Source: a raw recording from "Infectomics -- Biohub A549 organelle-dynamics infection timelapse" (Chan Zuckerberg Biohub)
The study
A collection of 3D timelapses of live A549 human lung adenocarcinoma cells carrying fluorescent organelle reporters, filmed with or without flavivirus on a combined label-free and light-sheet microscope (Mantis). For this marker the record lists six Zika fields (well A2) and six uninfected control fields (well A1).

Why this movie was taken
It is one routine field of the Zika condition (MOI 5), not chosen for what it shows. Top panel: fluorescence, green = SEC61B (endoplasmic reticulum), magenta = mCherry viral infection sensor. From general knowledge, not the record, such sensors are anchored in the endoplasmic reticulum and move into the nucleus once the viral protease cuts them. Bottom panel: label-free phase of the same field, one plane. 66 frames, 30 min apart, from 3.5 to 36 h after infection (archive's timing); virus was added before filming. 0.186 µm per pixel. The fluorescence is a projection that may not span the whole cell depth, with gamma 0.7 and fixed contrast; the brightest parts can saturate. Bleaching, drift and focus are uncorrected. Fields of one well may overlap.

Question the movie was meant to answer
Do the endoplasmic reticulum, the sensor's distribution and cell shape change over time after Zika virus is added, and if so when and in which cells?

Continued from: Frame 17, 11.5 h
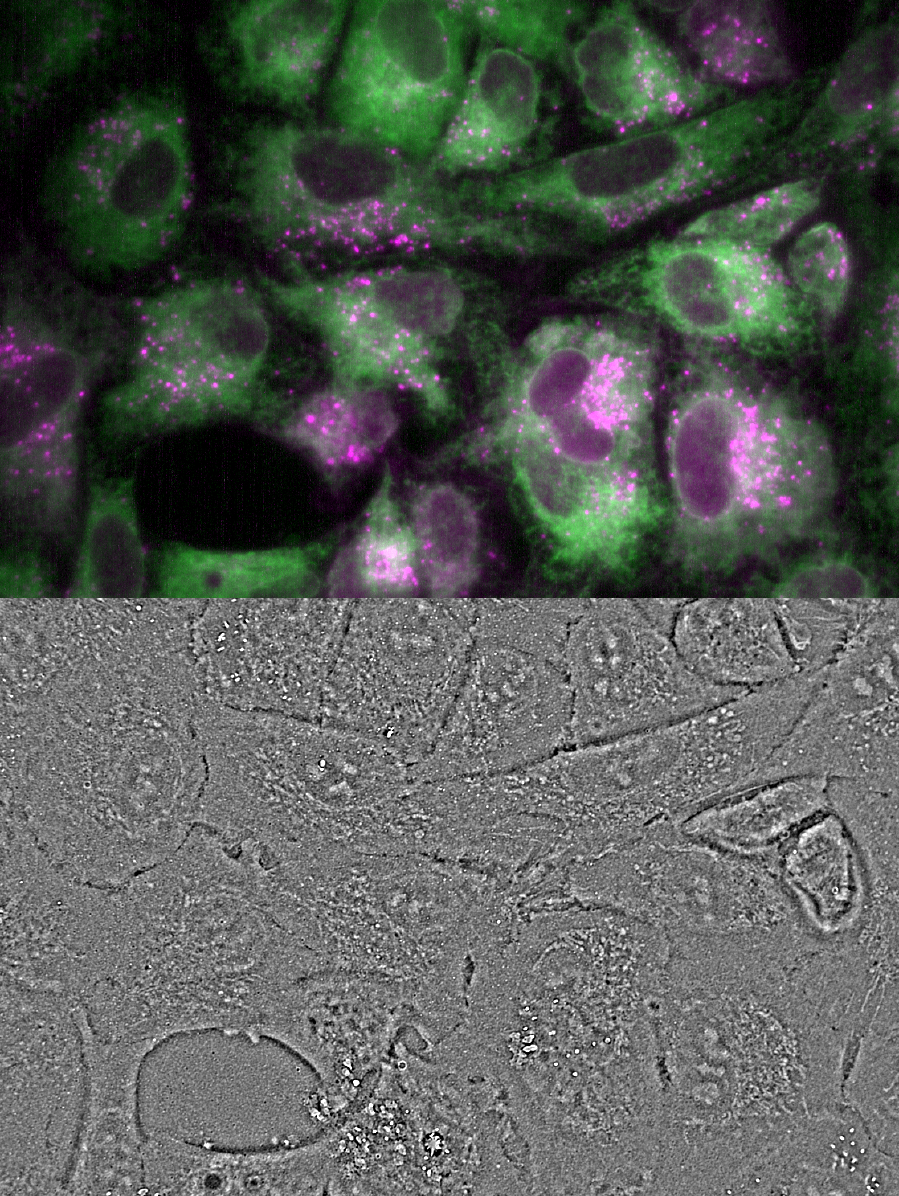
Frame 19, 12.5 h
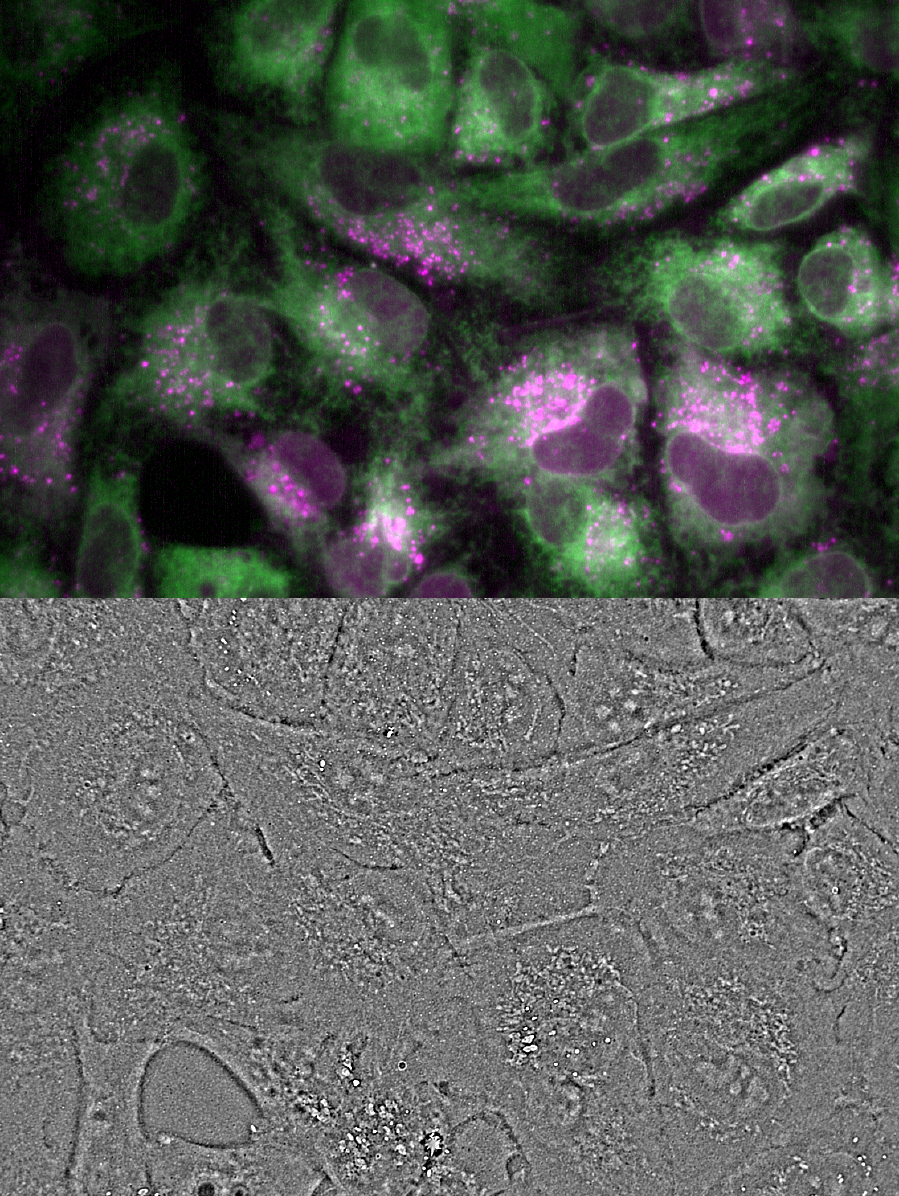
The sensor-rich cell's daughters beside the gap now re-import mCherry after mitosis: the upper one's dim, small nucleus has filled and enlarged by 12.0 h, and its sister also brightens while moving toward the lower border. This repeats the sequence in the large spread cell's progeny, again favouring sensor freed before division. The pair at the right is a useful contrast: both daughters flatten and regain sharp SEC61B rims, but their nuclei stay dim, so rebuilding a nucleus does not by itself fill it with sensor.

In the large spread cell's daughters, each nucleus and its puncta cluster swing round together by roughly a quarter turn, the concave side still facing the cluster. Cytoskeletal motors probably turn the nucleus together with organelles around the centrosome. The left daughter's lobes are clearly continuous by 12.0 h, confirming a lobed nucleus.

The gap shrinks, mostly after 12.0 h, as neighbouring cells advance. No interphase nucleus shows convincing new sensor entry.

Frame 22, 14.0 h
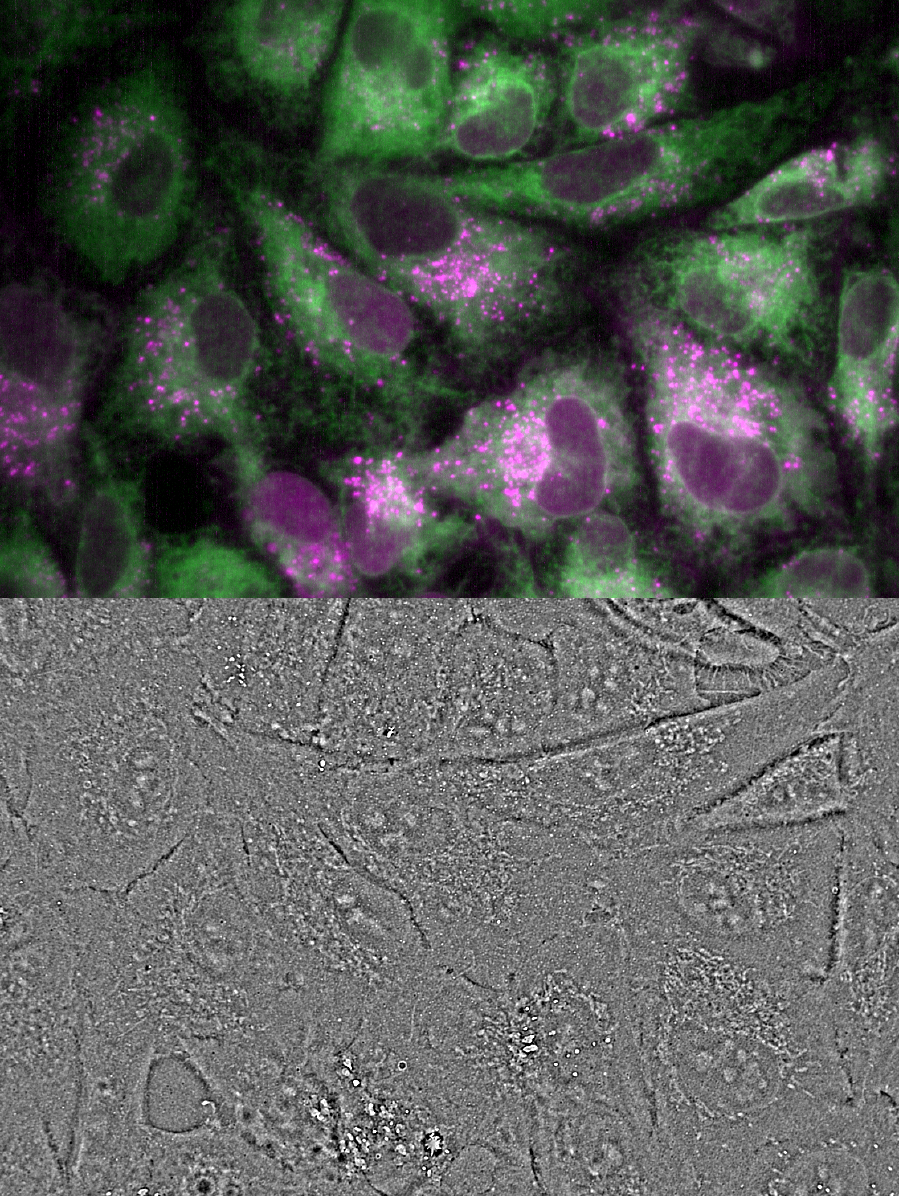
The gap's upper daughter goes on gaining nuclear sensor after its division should be complete. It had separated by 11.0 h, yet its nuclear mCherry rises about 1.6-fold from 12.5 to 14.0 h, while its puncta move from one flank of the nucleus to below it. The large spread cell's daughters refilled within an hour of dividing and have been steady since, so slow re-import explains this less well. It is an early hint that sensor is being freed, though one cell cannot establish protease activity. The gap itself shrinks to less than two-thirds of its area as neighbours close in.

The large spread cell's left daughter is probably repolarising. Its nucleus becomes upright by 13.5 h, with its concave side and puncta facing the process the cell sends toward the gap. Organelles ahead of the nucleus are common in migrating cells, so the kidney shape needs no Zika explanation.

The cell between this daughter and the far-left cell elongates, and its nucleus narrows. Its moderate sensor looks more distinct by 14.0 h, but ER partly covered it at 13.0 h, so uncovering or compaction explains this as well as import. At the upper right, a weakly labelled cell shrinks from its neighbours, leaving retraction fibres; mitosis or migration could do this.

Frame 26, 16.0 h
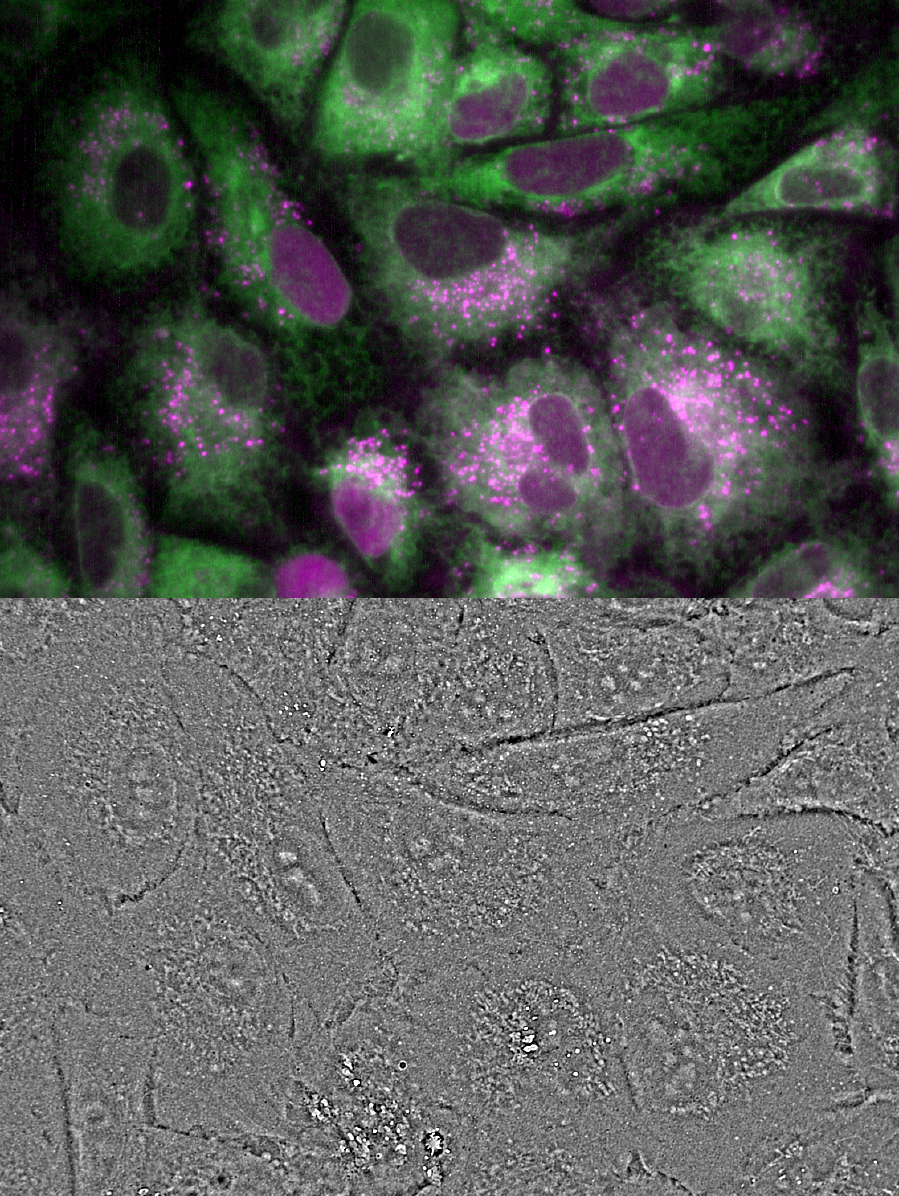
Several nuclei now gain sensor without dividing again, the first plausible sign of viral protease activity in this field. The two compact cells above the long bipolar cell are clearest. They are sisters from the upper-edge division at 9.5 h; their nuclei were dim at 12 h and hold at least twice as much mCherry by 16.0 h. The bipolar cell and the compact cell near the lower border rise more modestly, and the gap's upper daughter keeps brightening as it slips under the lower border. The elongating cell near the far-left cell gains only a little, so uncovering and compaction could still explain it. The far-left cell and the cell just below the bipolar one stay flat, so a field-wide focus change is unlikely. In uninfected fields of this experiment, no nucleus came to stand out like the lower-border ones by this stage, which weakens baseline leakage as the cause.

The large spread cell's left daughter loosens its compact puncta ball as its nucleus narrows to a dumbbell by 15.5 h, then shows two apparent bodies at 16.0 h. The lobes may still be joined by a thin or covered bridge. The cell also withdraws its process toward the gap and rounds its outline, so repolarisation did not persist. Neighbours seal the gap by 16.0 h, and cells otherwise remain spread.

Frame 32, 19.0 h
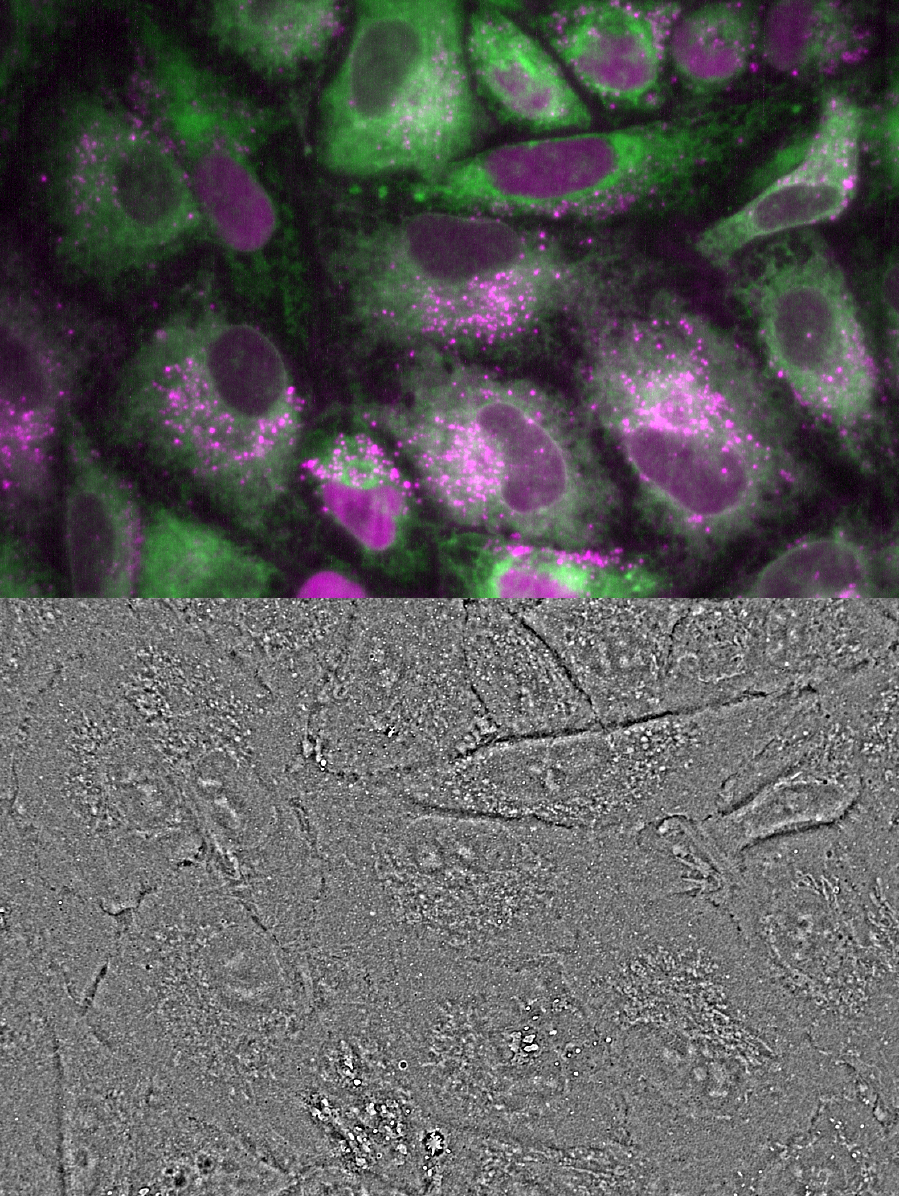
Sensor keeps accumulating in most nuclei that had begun to gain it, as expected if viral protease remains active there. Between 16.0 and 18.0 h, nuclear mCherry rises by roughly a quarter to two-fifths in both compact upper-edge sisters, the bipolar cell and the compact cell near the lower border, and most are brighter still by 19.0 h. A small step at 18.5 h also appears in dim nuclei and is probably imaging, but the rise precedes it. The far-left and central cells' nuclei stay near baseline before that step. The lower-border nucleus is becoming smaller and angular, which would add to its brightness by concentration. A third compact cell moves into view at the upper edge with sensor in its nucleus.

The elongating cell is the exception. It reverses course, carrying its nucleus back up beside the far-left cell, and its nuclear mCherry stays roughly level, so its earlier small gain is weak evidence for infection.

The large spread cell's left daughter shows one kidney-shaped nucleus from 16.5 h, so its two bodies were joined lobes. Its sister's nucleus and organelle cluster turn together, probably driven by cytoskeletal motors. At the right, one cell's nucleus emerges from overlying ER, still sensor-poor. The spindle-shaped cell above narrows and leaves retraction fibres, probably by migrating.

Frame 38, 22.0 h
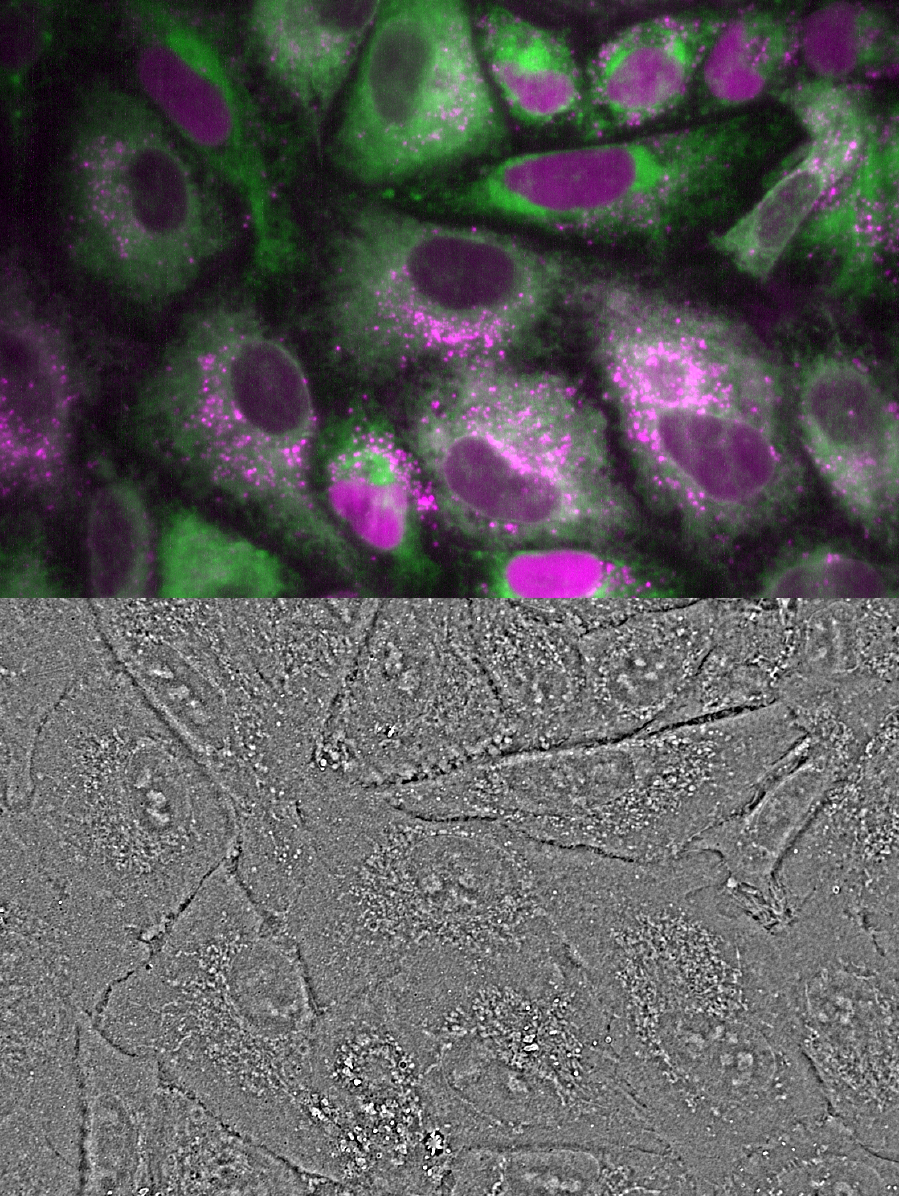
Nuclear sensor goes on rising, now paired with ER reorganisation in some of the same cells, making this the strongest infection evidence so far. The compact cells along the upper edge and, more modestly, the bipolar cell hold more nuclear mCherry by 22.0 h without dividing. In the leftmost compact cell, which gains most, SEC61B gathers into a bright mass pressed against a displaced nucleus. The compact cell near the lower border also concentrates ER beside its brightening nucleus, and the bipolar cell's ER thickens at both nuclear ends. One-sided ER is expected of Zika replication: in other work about 80% of infected A549 cells had replication vesicles clustered on one side of the nucleus by 24 h (PMC13288479). Cell compaction could produce some of it. A different cell, below the large spread cell's left daughter, moves up over the lower border by 21.0 h with an intense nucleus, so its onset was missed. The elongating cell's nucleus does not gain sensor. Neighbouring dim nuclei argue against a general focus change.

The large spread cell's left daughter turns its nucleus and organelles together by about a quarter turn. Its sister's puncta form a ring by 22.0 h, perhaps around the centrosomal region.

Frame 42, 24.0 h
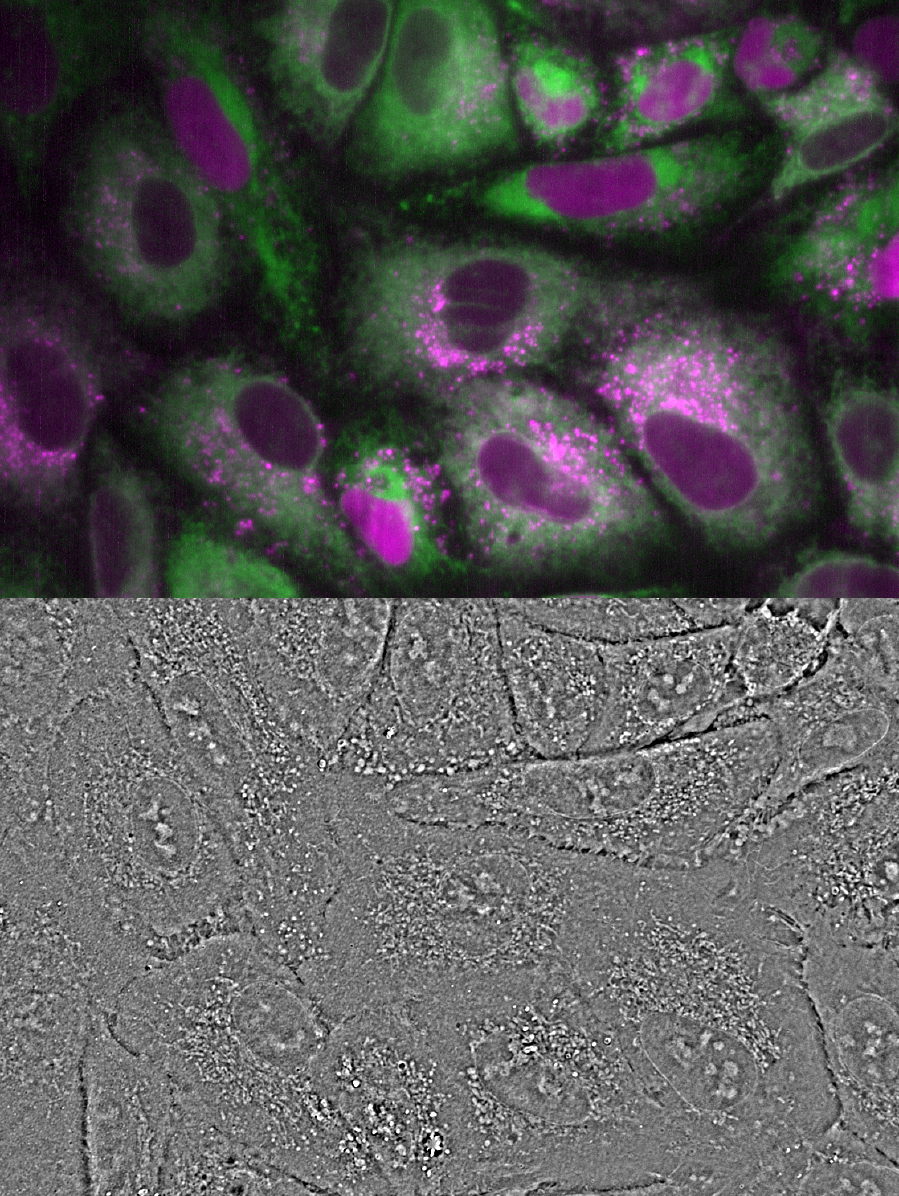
The cells with the strongest infection signs now also show deformed nuclei. In the leftmost compact cell at the upper edge, the dense SEC61B mass stays seated in the nucleus, which curves around it by 24.0 h. The third compact cell's sensor-rich nucleus also becomes crescent-like around an ER-containing body. The compact cell near the lower border keeps its ER mass beside a bright nucleus. Such juxtanuclear ER is where Zika replication compartments would be expected, although crowding could also dent nuclei. The bipolar cell's ER caps persist without clear further sensor gain. Another sensor-rich nucleus with clumped ER enters at the right from 23.0 h, but its onset was missed.

By contrast, the central cell's dim nucleus develops SEC61B-lined grooves by 24.0 h, probably envelope folds, so folding needs no sensor entry. The large spread cell's right daughter disperses its puncta ring by 22.5 h and smooths its nucleus by 23.5 h, showing reversible organisation. The spindle-shaped cell, still sensor-poor, migrates upward.

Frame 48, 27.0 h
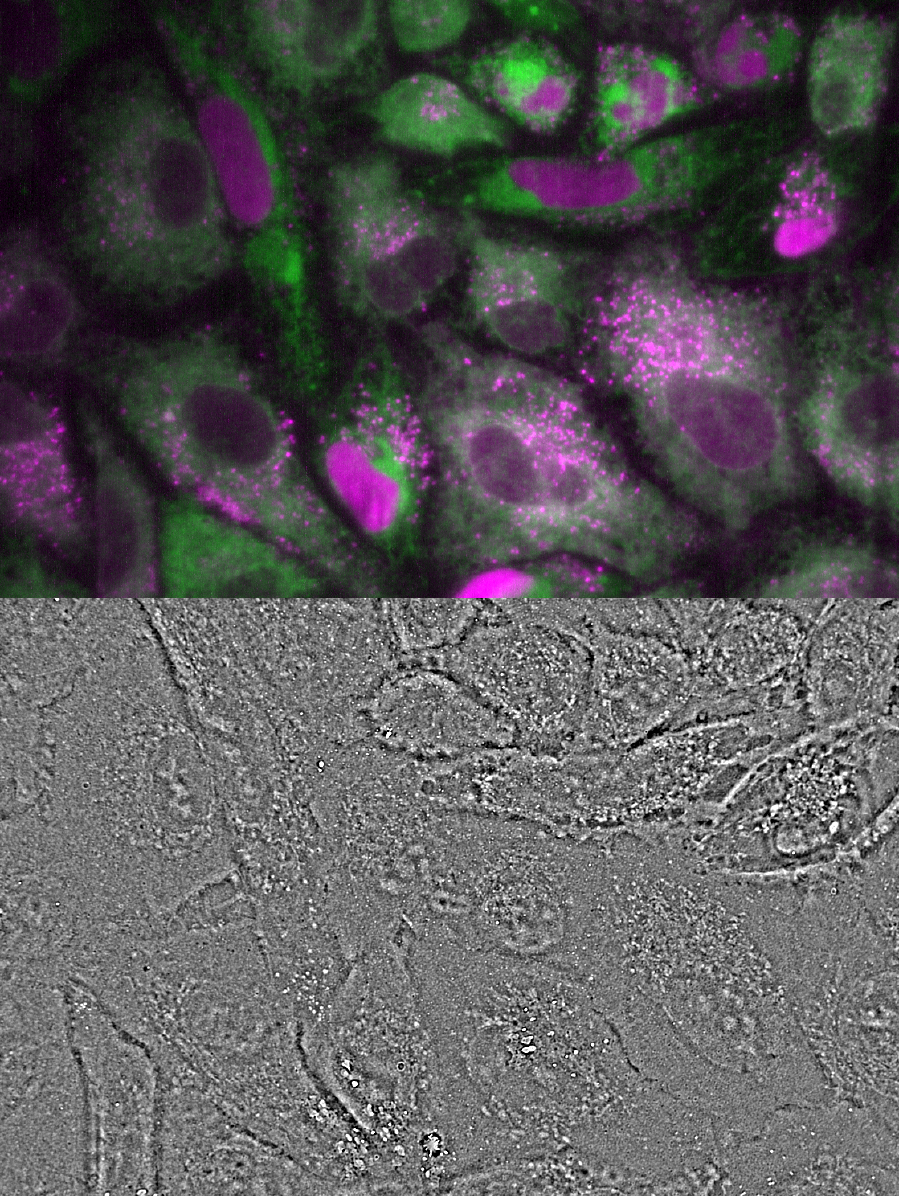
Cells with little nuclear sensor keep dividing, while the strongly sensor-positive cells do not. The central cell's puncta ring a darkened, rounded nuclear region at 24.5 h, it contracts by 25.0 h, and two daughters appear by 25.5 h. The SEC61B grooves noted at 24.0 h were therefore probably prophase envelope invaginations, not unrelated folding. Both daughters rebuild nuclei by 26.0 h and re-spread, but these stay dim, suggesting little cleaved sensor. A cell at the left border also divides by 25.5 h, and an ER-bright upper-edge cell contracts at 26.5 h and is probably two cells by 27.0 h.

The elongating cell now joins the cells with ER masses: a compact SEC61B-rich ball forms at one end of its nucleus by 27.0 h, although its nuclear sensor has barely changed since 23 h. The leftmost compact cell's ER mass now dwarfs its small nucleus.

The sensor-rich cell at the right moves inward with an intense, shrinking nucleus, sparse stranded ER and a contracted, granular body. This could be infection-related injury, though compaction also concentrates mCherry. An intense nucleus re-enters at the lower border, probably the one seen there at 21-23.5 h. The slight dimming in the large spread cell's daughters may be focus.

